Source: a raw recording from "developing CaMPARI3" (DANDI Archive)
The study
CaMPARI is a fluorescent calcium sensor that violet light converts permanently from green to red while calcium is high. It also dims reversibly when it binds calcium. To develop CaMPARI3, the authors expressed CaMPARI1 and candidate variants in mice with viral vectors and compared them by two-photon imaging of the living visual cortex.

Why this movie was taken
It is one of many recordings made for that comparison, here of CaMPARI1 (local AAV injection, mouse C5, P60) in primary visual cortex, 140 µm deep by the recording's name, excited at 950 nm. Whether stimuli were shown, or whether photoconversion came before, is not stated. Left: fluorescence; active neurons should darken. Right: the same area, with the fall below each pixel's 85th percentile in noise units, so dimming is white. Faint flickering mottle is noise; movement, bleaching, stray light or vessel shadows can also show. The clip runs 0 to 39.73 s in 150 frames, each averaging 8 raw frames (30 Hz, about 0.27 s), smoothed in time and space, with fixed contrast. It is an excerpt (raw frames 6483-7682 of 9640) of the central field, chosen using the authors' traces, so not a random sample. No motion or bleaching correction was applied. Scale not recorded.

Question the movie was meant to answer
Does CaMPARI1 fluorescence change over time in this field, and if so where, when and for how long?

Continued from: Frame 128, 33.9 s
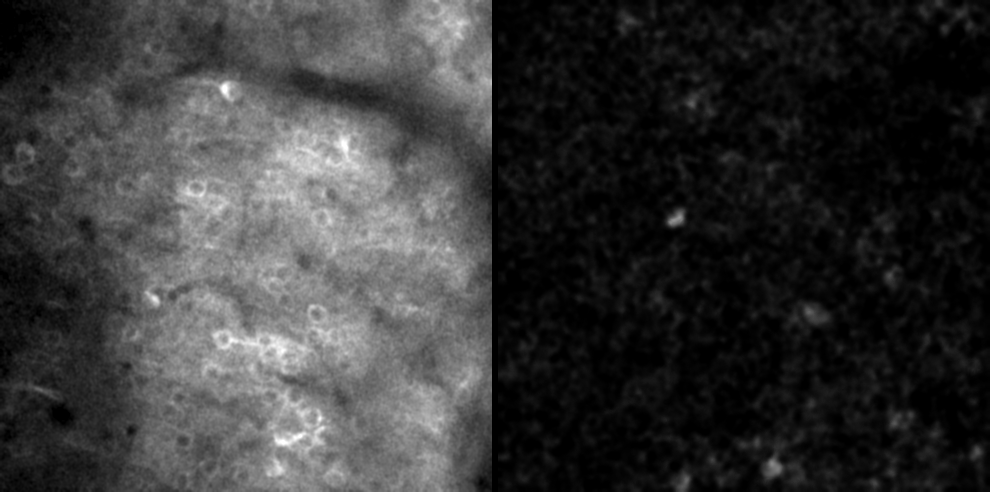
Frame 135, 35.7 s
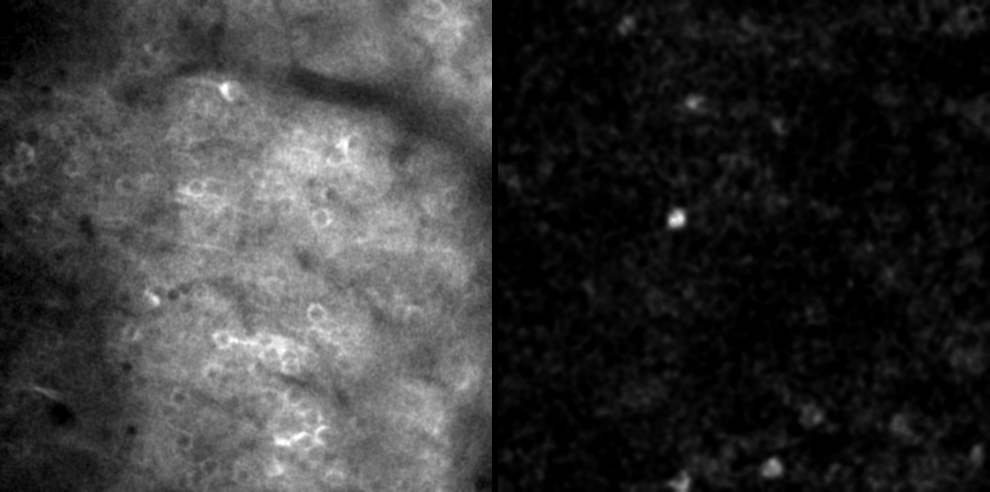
The half-ring cell's calcium probably stays high or rises further while the bright ring's neuron slowly recovers, so the two cells diverge. The half-ring's third episode grows into a compact, cell-sized patch by about 34.7 s and then nearly levels off, roughly 20% below its level before this fall. Continued firing could hold calcium there. The bright ring's neuron eases from about 13% to 8% below rest, leaving a faint cytoplasmic ring in the map; a short, weak burst with clearance afterwards would fit, and it has not fully recovered.

Another cell-sized site, beside the bright branched profiles, dims from about 35.2 s; the same site dimmed near 13.3 s, again late in a round, so it may be driven later than its neighbours. The cells below the vessel and at the lower edge stay dim although the neuropil mottle thins slightly, so uniform light loss cannot explain them. Ring-shaped cells elsewhere stay sharp, which leaves little room for drift.

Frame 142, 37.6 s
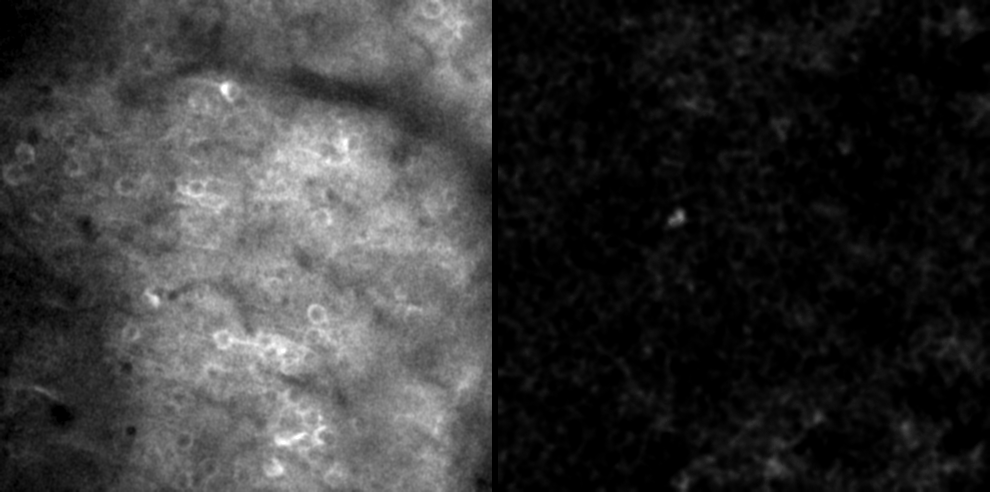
The half-ring cell and several lower-edge neurons are brightening again, most likely because calcium is falling in all of them as a shared drive ends. The half-ring's dimming holds to about 36.3 s, then weakens steadily, reaching half of its recovery by 37.6 s. The cell beside the bright branched profiles, darkest near 36.3 s, fades more slowly, and the lower-edge and below-vessel sites shrink into faint mottle.

The turn comes about 4 s after this round began, much as in the two earlier rounds, so the cells are being switched on and off on a regular schedule. Pumps clearing calcium and CaMPARI1 releasing it would give the gradual return. Bright structures elsewhere keep their place and sharpness, and no set of other cells fades as these reappear, so the tissue need not be moving back into the imaged plane.

The bright ring's neuron stays clearly visible throughout, only 5 to 8% below rest: strong calcium entry in it has happened once, not in every round.

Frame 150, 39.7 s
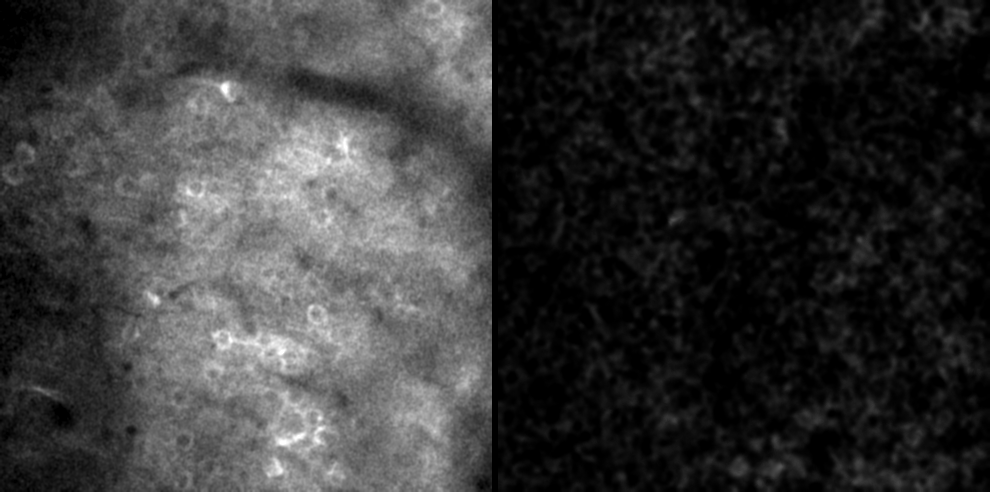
The half-ring cell completes most of its third recovery as its calcium falls. Its remnant dimming weakens between 37.9 and 38.9 s to a faint sliver, and its fluorescence returns to the level it had before this episode, though still below that at 20 s; some bleaching or leftover bound calcium could account for the difference.

No cell shows strong dimming by 38.7 s. Mottle then spreads through the neuropil by 39.5 to 39.7 s, with weak lower-edge patches. Part of this is the reduced averaging at the clip's end, which raises the noise, and part is a real dip of about 1 to 2% in the whole field, too small and diffuse to call firing.

The bright ring's neuron stays visible. CaMPARI1 fluorescence therefore changes locally and reversibly for seconds, in three rounds about 12 s apart: one cell responds very strongly once, the half-ring responds every time, and others respond by varying amounts. Calcium entering active neurons is the likeliest cause.

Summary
These are visual cortex neurons expressing CaMPARI1 in the cytoplasm, so cell bodies appear as rings around dark nuclei. Firing should let calcium in, and calcium binding dims the sensor until pumps and exchangers clear it. A few cells are still slightly dim at the start and recover by about 4 s. Scattered neurons then dim and recover in three rounds, beginning near 8.5, 20.5 and 32.5 s. The half-ring cell takes part every time, falling by about 30, 26 and 20%. The bright ring's neuron responds strongly only in the second round: it loses about 31% of its fluorescence between 20.5 and 21.9 s, becomes darker than the neuropil around it, holds to about 24.5 s and returns slowly by about 30.7 s. In the third it falls by about 13%. Cells at the lower edge, around the vessel and in the dimmer flank join in differing amounts. Meanwhile the tissue moves sideways by only about 1% of a cell body's width and the other rings stay sharp.

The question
Yes, CaMPARI1 fluorescence changes over time, locally and reversibly, in scattered cell-sized sites, while most of the tissue dips by only 2 to 4%. The strongest change is in the bright ring's neuron (22.1 s), with about 4 s of strong dimming and a tail of about 6 s. The half-ring cell dims three times (13.3, 22.1 and 35.7 s), reaching half of each fall near 9.3, 21.6 and 33.9 s and half of each recovery near 15.5, 26.9 and 37.6 s. Calcium is the likeliest cause: cells darken without a matching set of cells brightening, and the bright ring leaves a dark disc between neighbours that stay in focus. A slight shift in depth could still add to the changes in thin processes, and no electrical recording or calcium-insensitive marker proves firing.

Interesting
1. The rounds come about 12 s apart, and cells dim together for about 4 s. The file does not say whether stimuli were shown, but five other recordings from this dataset, one of them made during visual stimulation, dim with the same 12 s rhythm and nearly the same timing counted from the start of recording. A study comparing CaMPARI1 and CaMPARI2 in mouse visual cortex used gratings for 4 s with 4 or 8 s of grey between them [PMC9871923]. A repeated visual stimulus is therefore probable here. Confidence is high for the shared rhythm, moderate for the stimulus; the stimulus log would settle it.

2. The bright ring's neuron responds strongly in one round and weakly or not at all in the others, whereas the half-ring responds in all three. If successive stimuli differed in direction, this could be direction tuning, sharp in one cell and broad in the other. Confidence is low with three rounds; average the full recording by stimulus direction.

3. The bright ring dims in about 1 s, near the limit of the averaging, but takes about 6 s to recover. Slow calcium unbinding is a known weakness of CaMPARI1 [PMC6202339], so the tail may belong to the sensor more than to the cell. Confidence is moderate; compare the same cells with a faster sensor or a patch recording.

4. The bright chain and branched profiles dim by only 2 to 3%, no more than the neuropil. They could be quiet neurons, heavily expressing cells whose calcium the sensor buffers, or another cell type. Confidence is low; evoke firing and stain for cell identity.

